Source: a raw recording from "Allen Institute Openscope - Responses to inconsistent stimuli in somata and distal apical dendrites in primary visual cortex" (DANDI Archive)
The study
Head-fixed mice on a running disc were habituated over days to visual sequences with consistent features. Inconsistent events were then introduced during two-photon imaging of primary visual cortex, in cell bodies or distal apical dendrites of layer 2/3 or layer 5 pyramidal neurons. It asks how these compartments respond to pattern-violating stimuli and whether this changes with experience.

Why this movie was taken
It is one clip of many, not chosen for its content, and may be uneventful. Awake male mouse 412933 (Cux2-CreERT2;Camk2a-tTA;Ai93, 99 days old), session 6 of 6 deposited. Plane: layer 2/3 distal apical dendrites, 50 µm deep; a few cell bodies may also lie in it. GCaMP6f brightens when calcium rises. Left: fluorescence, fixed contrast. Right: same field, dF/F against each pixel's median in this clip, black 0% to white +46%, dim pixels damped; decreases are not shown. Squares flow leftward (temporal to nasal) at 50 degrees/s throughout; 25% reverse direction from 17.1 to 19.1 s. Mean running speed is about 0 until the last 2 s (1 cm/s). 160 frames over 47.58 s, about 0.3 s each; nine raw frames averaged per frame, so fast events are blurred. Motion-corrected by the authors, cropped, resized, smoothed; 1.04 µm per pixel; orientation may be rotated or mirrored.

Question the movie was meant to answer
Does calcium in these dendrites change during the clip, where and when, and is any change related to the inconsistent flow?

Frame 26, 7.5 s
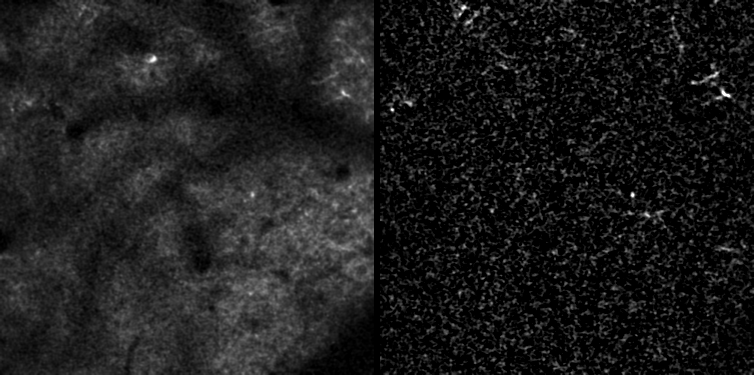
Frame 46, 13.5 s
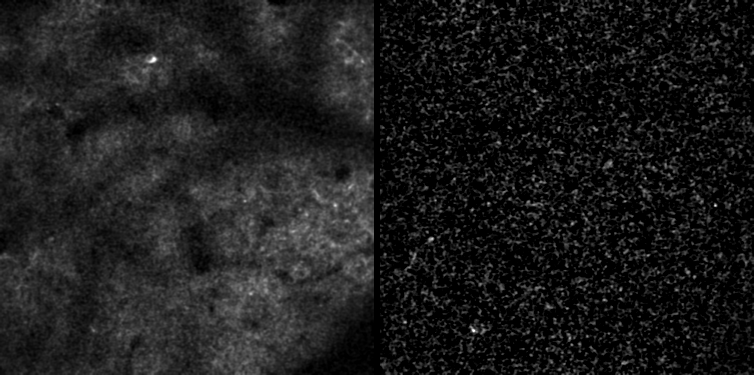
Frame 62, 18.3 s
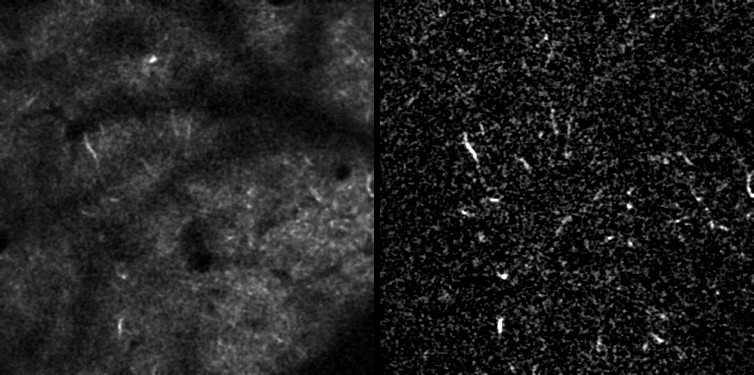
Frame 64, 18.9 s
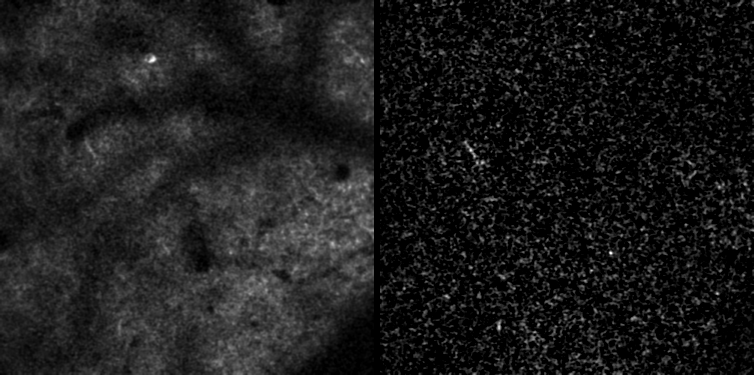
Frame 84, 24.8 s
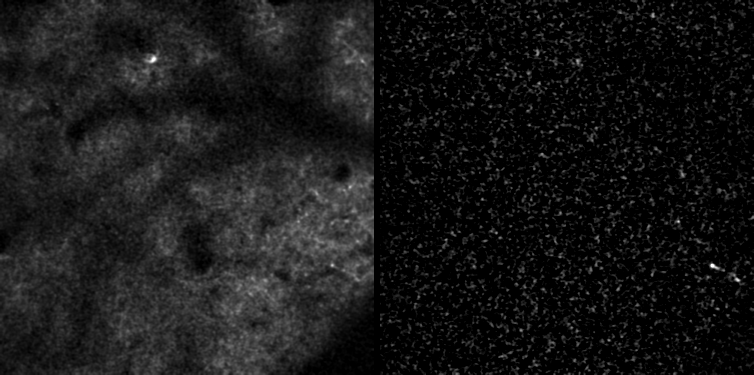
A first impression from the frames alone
A fork-centred group has two active configurations, and one followed the other in the same order twice. At 7.2 s and 20.9-21.2 s the fork is raised with the two segments about 160 µm away in the dense neuropil (configuration A). One frame later, at 7.5 and 21.5 s, the fork has lost most of an arm, and an oblique process beside it and a thin upright process stand out at matching positions (configuration B). Something like B returns more diffusely at 39.2 s. At 26.6 s A appears and fades by 26.9 s without B. A repeated A-to-B order could be calcium switching between branches of one tuft, or a second neuron following the first within about 0.3 s. Plain decay of A cannot explain new processes appearing. The sites and order are seen in frames; the mechanism is inference, and two repeats could be chance.

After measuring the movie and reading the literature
Two dendrite groups, one loosely following the other
Two sets of thin nerve-cell branches in one resting mouse's visual cortex light up separately: the second lit directly after the first in only 2 of the first set's 8 episodes, although all five of its flashes came within about two seconds after the first.

In this quiet mouse, short pieces of superficial dendrite brighten briefly and fade. The first reader noticed that a forked dendrite with two segments about 160 µm away (A) was twice followed one frame later by an oblique and a thin upright process (B). That is in the pixels: the fork core reaches 14 robust SD at frame 25 and about 10 at 71-72; the oblique reaches 6.4 at 26 and 7.6 at 73 (shapes).

Three tests the claim needs could not be run: tracing in a volume, calibrating axial motion, and lags over the whole session. Cell identity and mechanism are therefore untested. Lateral motion is excluded (at most 0.25 px).

Counting every occurrence weakens the strict claim. A has eight episodes, and B comes in the next frame after two. B has five events; two directly follow A, not beyond chance given population activity (p=0.15). The third strong B, at 133, comes without A's distant segments, though the fork core is active. A is not switched off when B appears; it decays as it does at 127-128, where no B follows. Correlations are 0.48-0.74 within A, 0.59 within B and 0.06-0.38 across.

In session 5 the same field shows A three times and B never. Injected B events would have been detected. A alone does not bring B, but without B the order cannot be tested there.

One result stands against an ordinary reading. All five B events fall within seven frames after A and none before. Corrected for window choice, p is 0.006-0.05 depending on the A threshold, but 0.006-0.10 for the three strong events alone. Only 5 of 462 site pairs are as one-sided, while pairs with two one-frame follows are common (39 against 26.5 expected).

The simplest account, an inference, is two separable dendrite sets, probably from different layer 2/3 neurons, joining some moments of raised activity. Even this is incomplete: the largest burst recruited neither. Branch switching is less likely, since reconstructed tufts show mostly global events. Neither group scored above threshold during the one inconsistent flow.

Nine-frame averaging cannot invent these processes, but it hides onset order below 0.3 s: the oblique is already slightly raised in A frames (1.8-2.1). A 47.6 s excerpt with five B events could produce the order by chance.

The dataset paper already reports weak correlations among dendritic segments, and ensembles with sequences are known in layer 2/3 somata. What is left as new is one pair's possible order, a lead for the full-session traces.

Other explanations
(1) Real A-leads-B order from coupling or ordered drive between cells: about 18%. For: 5/5 against 0/5, corrected p about 0.006-0.05; core-to-oblique correlation 0.43 at +1 frame against 0.18 at -1, partly A's slow decay. Against: 2 of 8 A episodes followed at once, 3 of 8 with no B within 7 frames; lags scatter over 1-7 frames; strong-event-only test not significant at two of three thresholds; 39 ordered pairs with at least two one-frame follows against 26.5 expected (95th percentile 35; inflated by bursts and duplicate sites). Session 5 had no B and neither supports nor refutes order.
(2) Switching between branches of one tuft: about 8%. For: oblique lies about 15 µm from the fork; core active at 133. Against: low cross-correlation, many A-only events, published tuft events mostly global.
(3) Focal shift swapping processes: about 5%. For: frames 27 and 132 look hazy; background component 4 is low at 27, 132 and 133 (-1.8, -1.4, -2.6) and mildly low at 26 and 73 (-0.8, -1.1), and component 2 is high at 132 (2.3). Its map is a broad regional pattern, which may be neuropil or tilt. Against: lateral shift at most 0.25 px, landmarks not dimmed, background patterns of B frames nearly uncorrelated. Not strictly excluded.
(4) Noise or display: below 1% for the configurations themselves.
(5) Response to inconsistent flow: not supported; no A or B score above 4 in frames 58-64, one pair before and one about 2 s after the violation. A single violation cannot test this well.

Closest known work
Nearest: PMC10192216 (opened, passages): same dataset, weak pairwise correlations among L1 dendrite segments. Left as new: only one concrete pair and its possible order.
PMC8376248 (opened, passages): V1 L2/3 ensembles recur over days, and seqNMF sequences persist; somata, many cells; here dendrites, one pair.
PMC6821494 (opened, passages): L2/3 and L5 motor cortex; most transients global, rare isolated branch events, branch-specific persistence; cells reconstructed, unlike here.
PMC6974354 (opened, passages): V1 L5 tufts, branch-specific events below 3%; different cell class.
PMC8979587 (opened, passages): L2/3 sister branches differ in spike-evoked calcium; fixed difference, not timed alternation.

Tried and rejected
Lateral motion, focus proxies and background similarity were tried as the cause of the swap: lateral motion is excluded, axial motion only made unlikely. Template search in session 5, with injection as positive control: B would have been found at up to 2 px misfit. Two further sites (232,132 and 252,195) were tested as part of B: strong at 26 and 133, weak at 73 (2.4, rank 6 when left out), so not a fixed part. Leave-one-out ranks of B at 26, 73 and 133 were 3, 3 and 1 of 160.
Withdrawn from my first version: that session 5 'lacks the order' (it lacks B, so order is untestable there), and that shared population drive explains both groups (the largest burst recruited neither).
Nine-frame averaging, smoothing and excerpting: averaging cannot create new sites, but it hides the true onset order, because oblique is already 1.8-2.1 in A frames, and two onsets less than 0.3 s apart can fall either side of a bin edge. The per-clip median baseline affects size, not place. The 47.6 s excerpt leaves five B events and could itself produce the apparent order.
Literature searches found no report of this ordering.

